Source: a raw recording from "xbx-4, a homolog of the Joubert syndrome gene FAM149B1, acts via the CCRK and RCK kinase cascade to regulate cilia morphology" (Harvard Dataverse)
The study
The authors study XBX-4, the C. elegans homolog of the Joubert syndrome protein FAM149B1, in sensory cilia. The collection holds GFP time-lapses of amphid, phasmid and AWA cilia in wild type and in mutants of dyf-18 (DYF-18 is the worm CCRK kinase), with kymographs and particle velocities.

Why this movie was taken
It is one of the wild-type AWA recordings, made to look for movement of XBX-4 in cilia. All deposited recordings are included, also those filed as not moving or discarded, so movement should not be assumed. It shows a live worm's head at the cilia of the AWA olfactory neuron. Grey is XBX-4::GFP from a gpa-4-derived AWA promoter (promoter and tag order inferred from the file name); dendrites and autofluorescence may also appear. Single plane, one channel, 398 frames 0.301 s apart, 0 to 119.4 s; 512 x 512 px at 0.133 µm per pixel. No stimulus is recorded; age, immobilisation and orientation are unknown. Light smoothing, fixed contrast with gamma 0.5 (bright spots may clip), no bleach correction. The stack was probably motion-aligned: shifting black edges and whole-image jumps or rotations can be artefacts.

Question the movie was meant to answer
Where is XBX-4::GFP in wild-type AWA cilia, and does any of it move along them?

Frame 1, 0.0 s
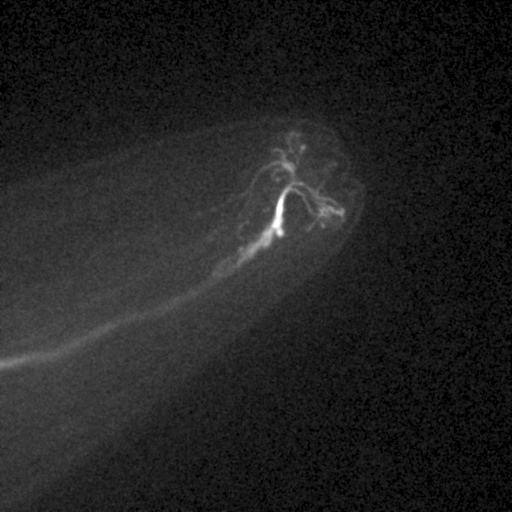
The AWA olfactory neuron sends a dendrite to the nose, where its cilium, embedded in the amphid sheath glia, splits into a tree of fine membrane branches carrying receptors for volatile attractants such as diacetyl. In C. elegans cilia generally, kinesin-II and OSM-3 drive intraflagellar transport (IFT) trains outward along microtubules and dynein returns them. Electron microscopy shows the AWA microtubules parcelled out unevenly among the branches, some of which have none [PMC3965213], and IFT has been seen in the AWA stalk but only very rarely in thin branches [PMC11593760]. XBX-4 is the homolog of a Joubert protein, and the recording asks whether it rides such trains, diffuses, or stays anchored.

In this frame XBX-4::GFP fills the neuron unevenly. It is faint along the dendrite, stronger in a ragged, widened stretch that is probably the distal dendrite and periciliary region, and strongest in a tapering stalk about 5 µm long with a bulge at its lower end. I read at least the narrow upper stalk as proximal cilium. The middle segment before AWA branches is only about 1.2 µm in electron micrographs [PMC3965213], so the broad lower stalk may belong to the periciliary compartment, and no base marker settles this. Beyond it the signal arches and divides into thin branches ending near the nose tip, so XBX-4 enters the arbor. A fainter second tree may be further branches or the contralateral AWA. Much of the stalk is clipped, so its enrichment cannot be quantified, and one frame cannot show transport.

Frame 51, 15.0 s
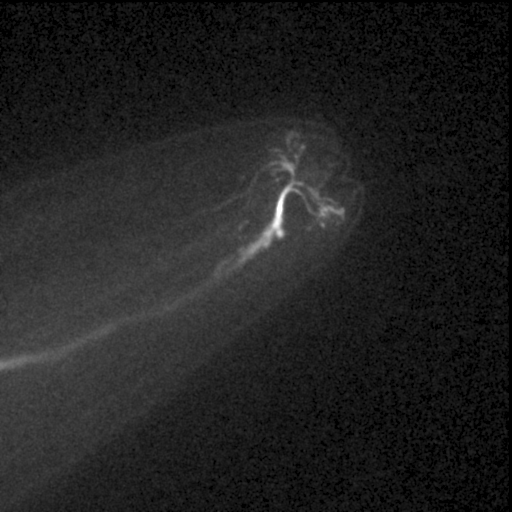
AWA keeps the same overall XBX-4::GFP distribution over these 15 s, but part of the protein in the upper stalk appears to move outward. Faint patches only about 6 to 8% brighter than the standing signal travel from the upper stalk toward the arch near 3 to 5 s and again near 14 s, at roughly 0.7 to 0.9 µm/s. That is the direction and speed expected of anterograde IFT, although no IFT protein is labelled and each patch is barely above noise. The clipped middle of the stalk would hide such movement. The neuron therefore combines a large standing pool, anchored or replaced as fast as it leaves, with a small fraction that is probably carried outward.

The arbor itself does not change. Averaged over several seconds, the second tree, its backward-running branch and the nose-tip tuft keep the same layout; twigs that seem to come and go between single frames are near the noise. A thin bridge joins the second tree to the stalk's arch, favouring one shared arbor over the contralateral AWA, though overlap in projection remains possible. The periciliary stretch and basal bulge already dim by about an eighth while the arch does not, so XBX-4 is not simply leaving for the arch; bleaching and a slow focus change are likelier.

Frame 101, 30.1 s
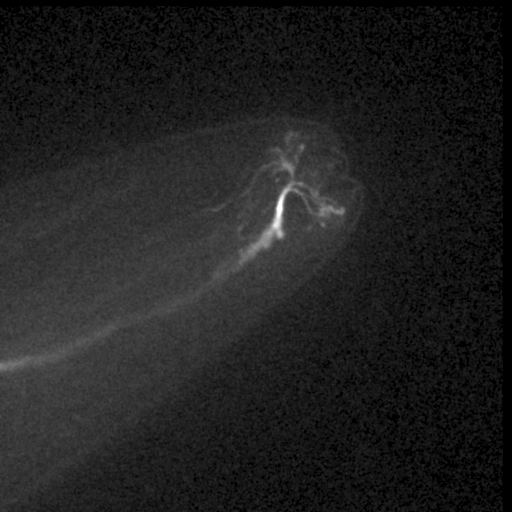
AWA keeps XBX-4::GFP concentrated in the stalk, with the periciliary stretch next and the dendrite faint, so the standing pool has now outlasted several expected IFT transit times. That fits anchoring or balanced exchange. Movement is less obvious than before: in the upper stalk a slightly dimmer gap travels toward the arch near 28 s at about 1 µm/s, as a stretch with fewer moving particles would, while the brightest part of the stalk is still clipped and could conceal more.

The outer part of the thin, backward-running branch becomes briefly distinct near 29 s, completing a path of more than 10 µm. A microtubule-based process could hardly grow that far in seconds, known AWA arbor remodelling takes far longer, and the same route, including its curve into the second tree's junction, was already faintly present at the start. Most likely a slightly different depth of the head is in focus, while the bulge and periciliary stretch dim a little further. XBX-4 redistributing into the branch is possible but unsupported. Either way, the branch contains XBX-4 along much of its length.

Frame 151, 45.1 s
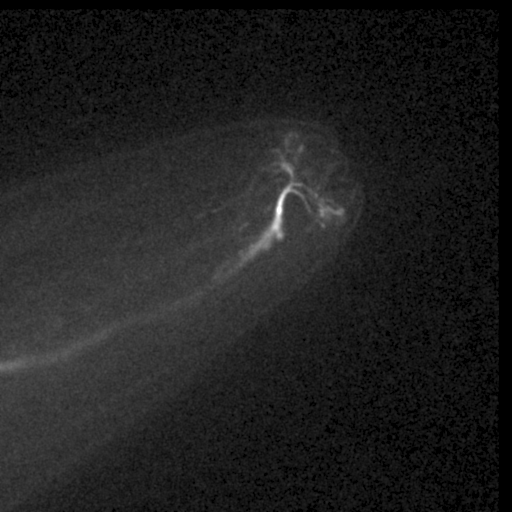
AWA still holds its main XBX-4::GFP pool in the stalk, now for 45 s. The strongest part appears to narrow from a long stretch to a compact mid-stalk spot, but this is mostly an unmasking: the whole stalk began above the display ceiling, and as it dims only the densest site stays there. The spot therefore probably marks a place that was richest in XBX-4 before it could be seen, rather than a cluster that formed or a train that arrived. The lower stalk and basal bulge each lose roughly a sixth of their signal over these 15 s, more than the surrounding tissue autofluorescence, so bleaching alone may not explain it; a slow focus change at the cilium base or modest XBX-4 loss could add to it.

Above the spot, one bright patch travels about 2 µm toward the arch near 38 s, at roughly 0.5 to 0.7 µm/s. This is again what an anterograde train carrying XBX-4 would look like, against a much larger stationary signal.

The backward-running branch and the second tree keep their routes when several frames are averaged, so their flicker in single frames reflects weak signal near the noise and slight focus changes, not branch growth or retraction.

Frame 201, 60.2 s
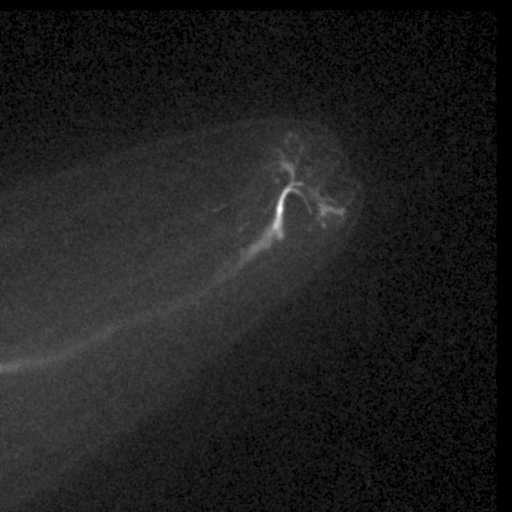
AWA keeps a compact XBX-4::GFP spot at the same place, about halfway up the stalk, for the full 15 s, long enough for an IFT train to have left. A locally retained XBX-4 pool fits best. The spot lies where the stalk narrows, with a broader but dimmer segment below it, so greater thickness alone is a poor explanation; better focus there remains possible, as do repeated trains pausing at that site. The narrowing could be where the cilium leaves the periciliary compartment, but this is a guess without a base marker.

In the upper stalk a bright patch drifts toward the arch near 57 s, at somewhere between 0.4 and 1 µm/s, so a small outward-moving fraction probably continues beside the fixed pool. It cannot be followed into the branches. The bulge and periciliary stretch dim further.

Farther out, the arbor keeps its layout: averaged over a few seconds, the upper arch branch still reaches the nose-tip tuft and the second tree and its backward-running branch persist. A small spot beside the second tree's junction has been present since the start and does not move. It could be a branch crossing the focal plane or a local XBX-4 accumulation.

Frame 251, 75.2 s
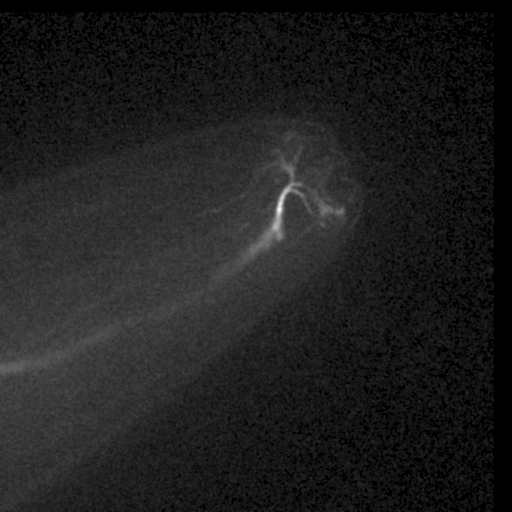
AWA still keeps its main XBX-4::GFP pool in the stalk, and the mid-stalk spot stays in place for another 15 s while its signal falls by roughly 15%. The lower stalk and bulge fall by a similar amount, and the surrounding tissue autofluorescence by only 2 to 3%. Bleaching, defocus and a real loss of XBX-4 could all contribute, and the movie cannot separate them.

The upper stalk shows modulations moving toward the arch: a dim gap near 61 s at about 1 µm/s and a weaker bright patch near 66 s. Comparable inward movement does not stand out. The protein therefore probably keeps being carried outward past the fixed spot, in amounts small compared with what stays behind, although one faint streak alone would not be convincing.

The backward-running branch keeps its path and its curve into the second tree's junction. This suggests that it belongs to that tree and, through the bridge to the arch, to the same AWA arbor. The upper arch branch reaches the nose-tip tuft, and the small spot beside the junction persists, somewhat weaker. A stable arbor therefore holds XBX-4 well into its fine branches.

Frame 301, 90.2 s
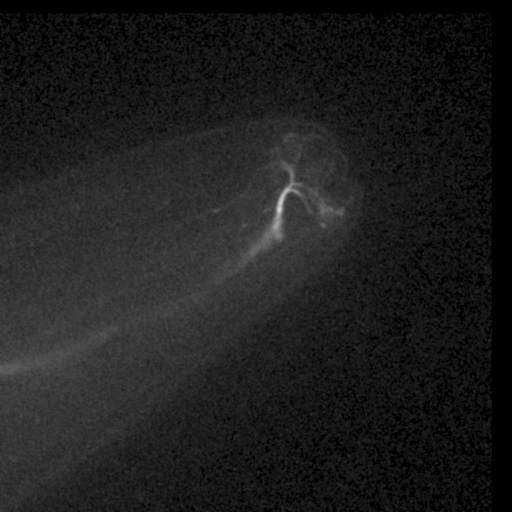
AWA still holds XBX-4::GFP in the stalk, and the mid-stalk spot has now kept its place for about 45 s. It stays compact but loses about another quarter of its signal, reaching its weakest so far at 90 s. The bulge and periciliary stretch also weaken and their outlines soften, while the arch keeps most of its strength. The base of the cilium is therefore probably sliding out of focus, on top of bleaching; some loss of XBX-4 cannot be excluded. A retained pool remains the best reading of the spot, with exchange at a fixed site possible.

This interval contains the clearest moving feature. Between about 78 and 83 s a patch roughly 7% brighter than its surroundings leaves the region just above the spot and travels nearly 2 µm toward the arch, at about 0.4 to 0.7 µm/s. The clipping has now gone from the stalk, so it can be followed from nearer the spot than before. Direction and speed fit XBX-4 riding an anterograde train, though without an IFT marker the carrier is inferred.

The stem from the arch to the second tree and the small spot below the nose-tip tuft stay in place at steady strength, as does a spot on the backward-running branch. These could be local XBX-4 accumulations or branches crossing the focal plane.

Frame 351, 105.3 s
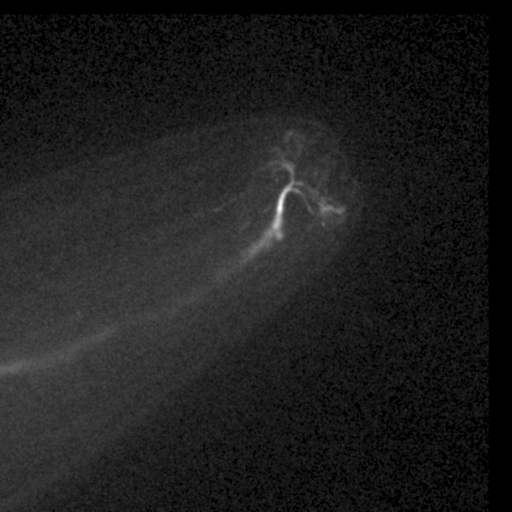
AWA keeps XBX-4::GFP in a fixed pattern, and the mid-stalk spot has now held its position for about a minute. It weakens and softens until 104 s; then, within about 0.6 s, the spot gains about half, the lower stalk and basal bulge about 40%, and the tuft, periciliary stretch and second tree 14 to 21%, while the arch and surrounding tissue barely change. XBX-4 delivered by trains would reach these places one after another over seconds, so a simultaneous gain with sharper outlines points to the cilium base jumping back toward focus. Much of the preceding fade was therefore defocus. The recovery is incomplete, however: the bulge and lower stalk remain at about half their starting signal or less, and tissue autofluorescence has fallen by about a fifth, so bleaching is real and incomplete refocusing or XBX-4 loss remains possible.

In better focus, the bulge looks like a short lobe beside the stalk's base, perhaps a periciliary membrane fold. The backward-running branch again traces its route into the second tree's junction, fitting one arbor. The faint spot beside the stem stays where it was, probably a branch crossing focus or a small local XBX-4 accumulation. No convincing outward-moving patch stands out in the stalk here, where poor focus would have hidden weak ones.

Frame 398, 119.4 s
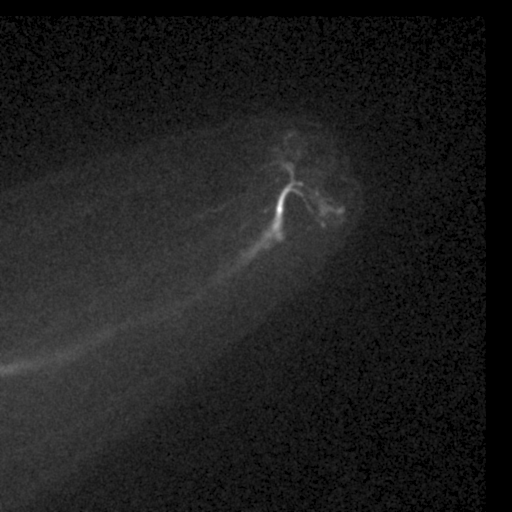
AWA ends the recording with XBX-4::GFP distributed much as it began: highest in the stalk, intermediate in the periciliary stretch, faint in the dendrite and present far into the arbor. The mid-stalk spot is compact and steady and has held its place for about 75 s, while the basal bulge blurs and weakens again, so the two probably lie at slightly different depths. XBX-4 retained near the narrowing of the stalk remains the best reading.

In the last frame the lower arch branch seems to reach the small spot below the nose-tip tuft. That spot may therefore be this branch's tip or a bend in it, rather than an isolated accumulation. The upper branch still leads toward the tuft and the backward-running branch keeps its course, so the arbor remains stable.

No clear moving patch stands out in these last 14 s. Over the recording as a whole, however, faint modulations of the upper stalk run mainly toward the arch, at about 0.5 to 1.1 µm/s, as expected of anterograde IFT. XBX-4 thus probably moves outward in the stalk in small amounts and fills AWA's fine branches, but I could not follow movement into those branches, nor establish a return flow.

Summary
AWA detects volatile odours through a branched cilium at the nose, and XBX-4::GFP extends from its dendrite into these branches. At 0 s the protein is strongest in a roughly 5 µm stalk, weaker in the ragged periciliary stretch, faint in the dendrite, and visible in the arbor. This order persists to 119.4 s, so AWA maintains a standing pool by anchoring or balanced exchange. A compact mid-stalk spot stands out from about 45 s, mostly because the rest of the clipped stalk dims around it, and stays in place to the end. Against this pool, faint patches in the upper stalk move mainly outward. The branches keep their layout; their flicker is focus and noise.

The bulge and lower stalk lose well over half their signal by 104 s, then recover partly within about 0.6 s, too fast for delivery by trains and best explained by a jump back toward focus. They still end at less than half their starting signal, while tissue autofluorescence falls by about a fifth to a quarter. Bleaching and incomplete refocusing therefore both contribute, and modest XBX-4 loss cannot be excluded.

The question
The movie shows location fairly clearly: XBX-4::GFP is concentrated in the stalk and periciliary stretch and reaches fine branches, including the nose-tip tuft and the backward-running branch. Without a base marker the compartment names remain inferred; electron microscopy gives AWA a middle segment of only about 1.2 µm before it branches [PMC3965213], so the broad lower stalk may be periciliary. Transgene expression may not match native levels.

It supports movement with moderate confidence. In the upper stalk, patches and gaps differing by only about 6 to 10% from their surroundings travel toward the arch at about 0.5 to 1.1 µm/s, for example near 4, 14, 38 and 78 to 83 s; about seven outward streaks stand out against one inward. Signals at points farther along the upper stalk lag in proportion, while the lower stalk, the arch and the neighbouring tissue show no such lag. A second wild-type recording behaves similarly, and a dyf-18 mutant recording shows clearer, slower outward tracks. This fits anterograde IFT, which others saw in the AWA stalk but very rarely in its thin branches [PMC11593760]. Return movement is not established, movement in the branches is unresolved, clipping hides the middle of the stalk for the first minute, and the carrier is inferred.

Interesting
1. The mid-stalk spot stays put while its surroundings dim, and it sits where the stalk narrows, which argues against simply thicker cilium. It could be a retained XBX-4 pool near the start of the cilium, perhaps a transition-zone or microtubule-linked site. Position: confident; cause: low confidence. Test with transition-zone and basal-body markers, and photobleach the spot to measure exchange.

2. Only a small part of the stalk's XBX-4 appears to move, yet the protein reaches most visible branches, some of which may lack microtubules. Trains might deliver it through the stalk, with diffusion or membrane association filling the branches. Presence: fairly confident; mechanism: a guess. Test by imaging an IFT protein alongside, photobleaching the stalk and single branches, and comparing free GFP.

3. The basal bulge resolves at times as a side lobe, and the periciliary stretch looks ragged. XBX-4 could occupy membrane folds used for ciliary delivery or endocytosis. Low to moderate confidence, since overlap in projection could mimic a lobe. Test with z-stacks, membrane and endosomal markers, and endogenously tagged XBX-4.

